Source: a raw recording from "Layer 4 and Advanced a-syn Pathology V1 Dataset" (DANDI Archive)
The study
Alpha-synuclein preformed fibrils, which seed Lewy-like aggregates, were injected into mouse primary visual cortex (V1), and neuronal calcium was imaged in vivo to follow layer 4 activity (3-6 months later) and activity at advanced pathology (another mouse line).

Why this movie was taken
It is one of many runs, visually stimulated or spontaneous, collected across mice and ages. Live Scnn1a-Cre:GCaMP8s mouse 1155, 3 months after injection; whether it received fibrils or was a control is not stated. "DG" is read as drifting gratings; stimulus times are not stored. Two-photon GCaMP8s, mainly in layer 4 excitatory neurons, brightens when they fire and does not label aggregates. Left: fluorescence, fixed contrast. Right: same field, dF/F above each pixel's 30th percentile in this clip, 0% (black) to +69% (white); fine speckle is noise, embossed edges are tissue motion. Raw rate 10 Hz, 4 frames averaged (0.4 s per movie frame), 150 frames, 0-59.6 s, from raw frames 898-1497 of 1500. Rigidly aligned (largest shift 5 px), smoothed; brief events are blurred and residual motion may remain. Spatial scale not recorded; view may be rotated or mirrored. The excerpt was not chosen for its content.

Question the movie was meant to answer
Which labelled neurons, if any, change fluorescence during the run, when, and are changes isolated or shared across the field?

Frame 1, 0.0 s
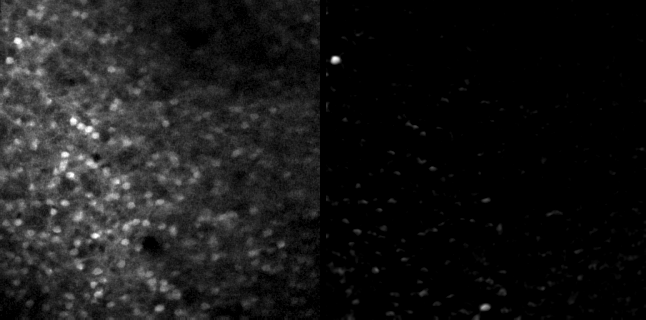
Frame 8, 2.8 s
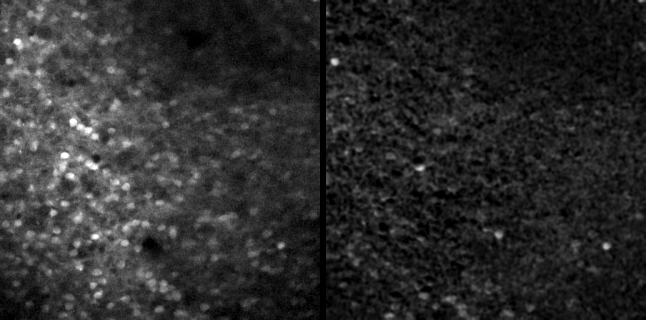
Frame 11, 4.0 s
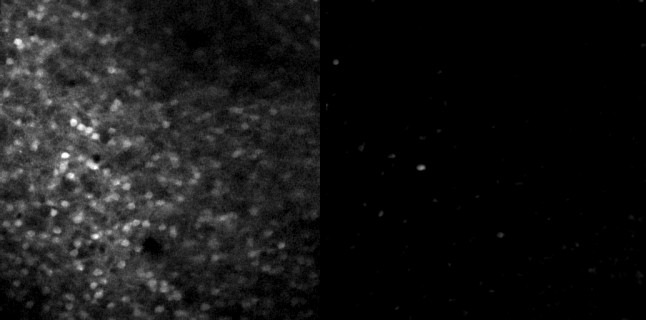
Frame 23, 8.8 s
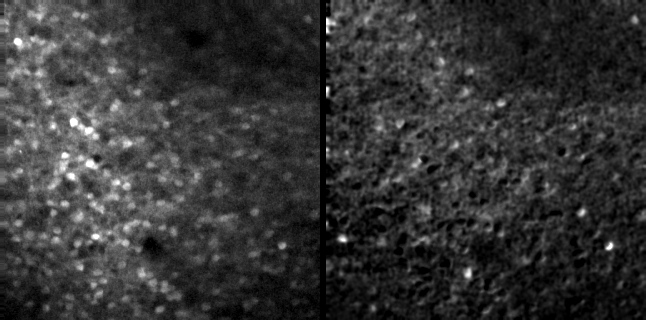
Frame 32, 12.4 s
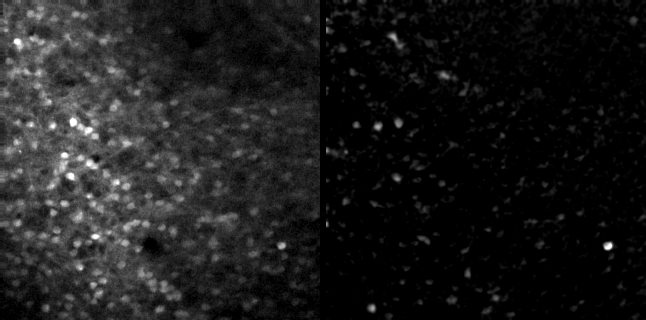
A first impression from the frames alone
Field-wide neurite signal swings with a period of about 4 s although somata do not fire together. Frames: the haze repeatedly rises and collapses (troughs near 4, 16, 20, 24, 36, 44 and 48 s) while only a few somata are bright at any time. The notes report that the rhythm is in step in all four quarters and that quiet cells gain no contrast when it falls, which argues against focus alone. Established: neuropil pools many axons and dendrites and can follow gratings more reliably than nearby cell bodies. Inference: repeated visual drive reaches the network broadly but takes only a few somata to strong firing. An intrinsic slow rhythm, breathing-linked motion or haemodynamic absorption are alternatives.

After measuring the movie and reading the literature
Visual-cortex haze pulses every four seconds during stimulation
In mouse visual cortex the diffuse glow between nerve cells carries a rhythm of about four seconds in all five visually stimulated recordings examined (three mice), and none was found in the single spontaneous recording, so an ordinary response to a repeating visual stimulus is the likeliest cause, although stimulus times were not available to prove it.

The cause cannot be proved here: stimulus times are not stored, and no same-day blank run was available. What can be shown is the rhythm and where it occurs.

The diffuse glow between labelled cells varies by about 7% (sd), in step across all four quarters (lowest correlation 0.88), with its largest spectral peak at 4.0 s. In this clip alone the period is only suggestive: it holds 17% of the high-passed variance, and a search over all periods gives p of about 0.07. Several troughs miss the beat.

The other movies strengthen it. Five of five stimulated clips, from three mice, have a best period of 3.94-4.04 s, where chance would put 2-4% of clips. The one spontaneous clip does not (R2 0.021). A test rhythm of 8% added to that clip was always recovered and one of 3.6% in 8 of 12 phases, but one of 2.5% in only 4 of 12, so this negative is firm only for strong rhythms. A grating repeated every 4 s is the likeliest clock; that is inference.

Some measurements count against it. In one stimulated clip, regressing out image correlation halves the 4 s line (0.165 to 0.074); the other four keep it. The start phase agrees in only four of five runs. In mouse 1155 up to a third of the rhythm here may be an additive, square-like component, from stray monitor light or out-of-focus neuropil. In general, though, amplitude scales with tissue brightness (3 to 53 units in mouse 1161), which stray light would not do. Averaging would strongly damp aliased breathing, but not an aliased source near 10 Hz; the raw frames needed to exclude that were unavailable. The right panel's blackouts are exaggerated by its clipping. The excerpt is 60 s of 150 s.

The statement that somata do not fire together needs softening. With each cell's haze contribution removed, pairs are nearly uncorrelated (0.09 against 0.89 for neuropil), and on average 1.8% of 192 cells are active in a frame. But 3.1% are active in the brightest quartile of haze and 0.47% in the dimmest. The direction is the same in six of six clips, the spontaneous one included, so it is not specific to gratings.

The biology is ordinary. Coherent, reliable neuropil with weakly correlated cells is reported for mouse V1 layer 2/3 (PMC5519560), and separable neuropil and somatic responses for Scnn1a-Cre layer 4 (PMC6971207). Nothing links it to fibrils; treatment is not stated. What remains is practical: the haze may help recover a missing stimulus clock. Aligning the full runs with the stimulus log, and a covered-screen run, would settle the source.

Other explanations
(1) Monitor light leak: about 0.05 as the main cause; about 0.5 as a minor contributor in mouse 1155. For: in both its DG clips the 4 s amplitude extrapolates to a positive value at zero fluorescence (2.1 raw units of about 6 here, i.e. up to a third; 3.9 in the sister run), and the residual is square-like here. Against: amplitude scales with brightness (4.1 to 8.5 here; 3.3 to 53 in mouse 1161), and intercepts are about zero or negative in the other 3 DG clips (-4.4, -0.7, +0.2). Out-of-focus neuropil gives a broad term too. Dark levels are estimates. 
(2) Intrinsic slow rhythm or arousal: about 0.05 for the 4 s line; likely much of the rest. Against: the same period in 3 mice and not found in the spontaneous clip, which shows swings of about 20 s. 
(3) Motion, breathing or focus: about 0.03. For: contrast ratio carries 4 s here; image correlation does in rec_16239233. Against: 4 of 5 DG clips keep the line after regression. True z-shift is unmeasured. 
(4) Sampling alias: about 0.03. At 10 Hz raw rate, a 9.75 or 10.25 Hz source (for example a fast heartbeat) would appear at 4 s and survive 4-frame averaging (gain 0.98); breathing near 2.25-2.75 Hz only at about 0.1. An identical alias in 3 mice is unlikely for a heartbeat; an equipment source should also appear in the spontaneous run. Raw frames were not available. 
(5) Haemodynamic absorption: about 0.02 as main source; no calcium-independent channel. 
(6) Right-panel clipping at the 30th percentile exaggerates blackouts, but the left panel shows the swing.

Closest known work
Nearest: PMC5519560 (opened passages; Front Neural Circuits 2017): mouse V1 layer 2/3, moving gratings of 500-600 ms with 1.5 s gray. Neuropil is more reliable than neighbouring somata and highly coherent to at least 200 um; cell-to-cell noise correlations are near zero. Same: coherent neuropil, weakly correlated somata. Differs: layer 2/3, OGB/GCaMP6s, known stimulus times, no fibrils. 
PMC6971207 (opened passages; Front Cell Neurosci 2020): Scnn1a-Cre layer 4 GCaMP6f endoscopy in V1; neuropil and somatic responses to phase-reversing gratings change in opposite directions with familiarity. Same: layer 4 line, neuropil/soma dissociation. Differs: one-photon, plasticity across days. 
PMC8643497 (opened passages): calcium imaging of cortex after striatal fibril seeding; neuropil only as a correction in the passages found. 
PMC5955878 (abstract opening only): neuropil and cells in V1 of epileptic mice. 
What is left as new: only that this dataset carries a 4 s rhythm that might recover its missing stimulus clock; no new biology.

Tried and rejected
Motion and image-correlation regression as the cause (rejected in 4 of 5 DG clips; rec_16239233 is equivocal). Light leak as sole cause (rejected by brightness scaling). Right-panel clipping (the swing is in the left panel). Shared start phase across runs (4 of 5; not significant). 2 s and 8 s periods (this clip 0.041 and 0.031). Fixed 0.7 neuropil subtraction left shared haze in the cells, so a robust per-cell slope was used. Activity-fraction power at 4 s was uninformative: 0.016 in this clip, 0.086 in the spontaneous clip.

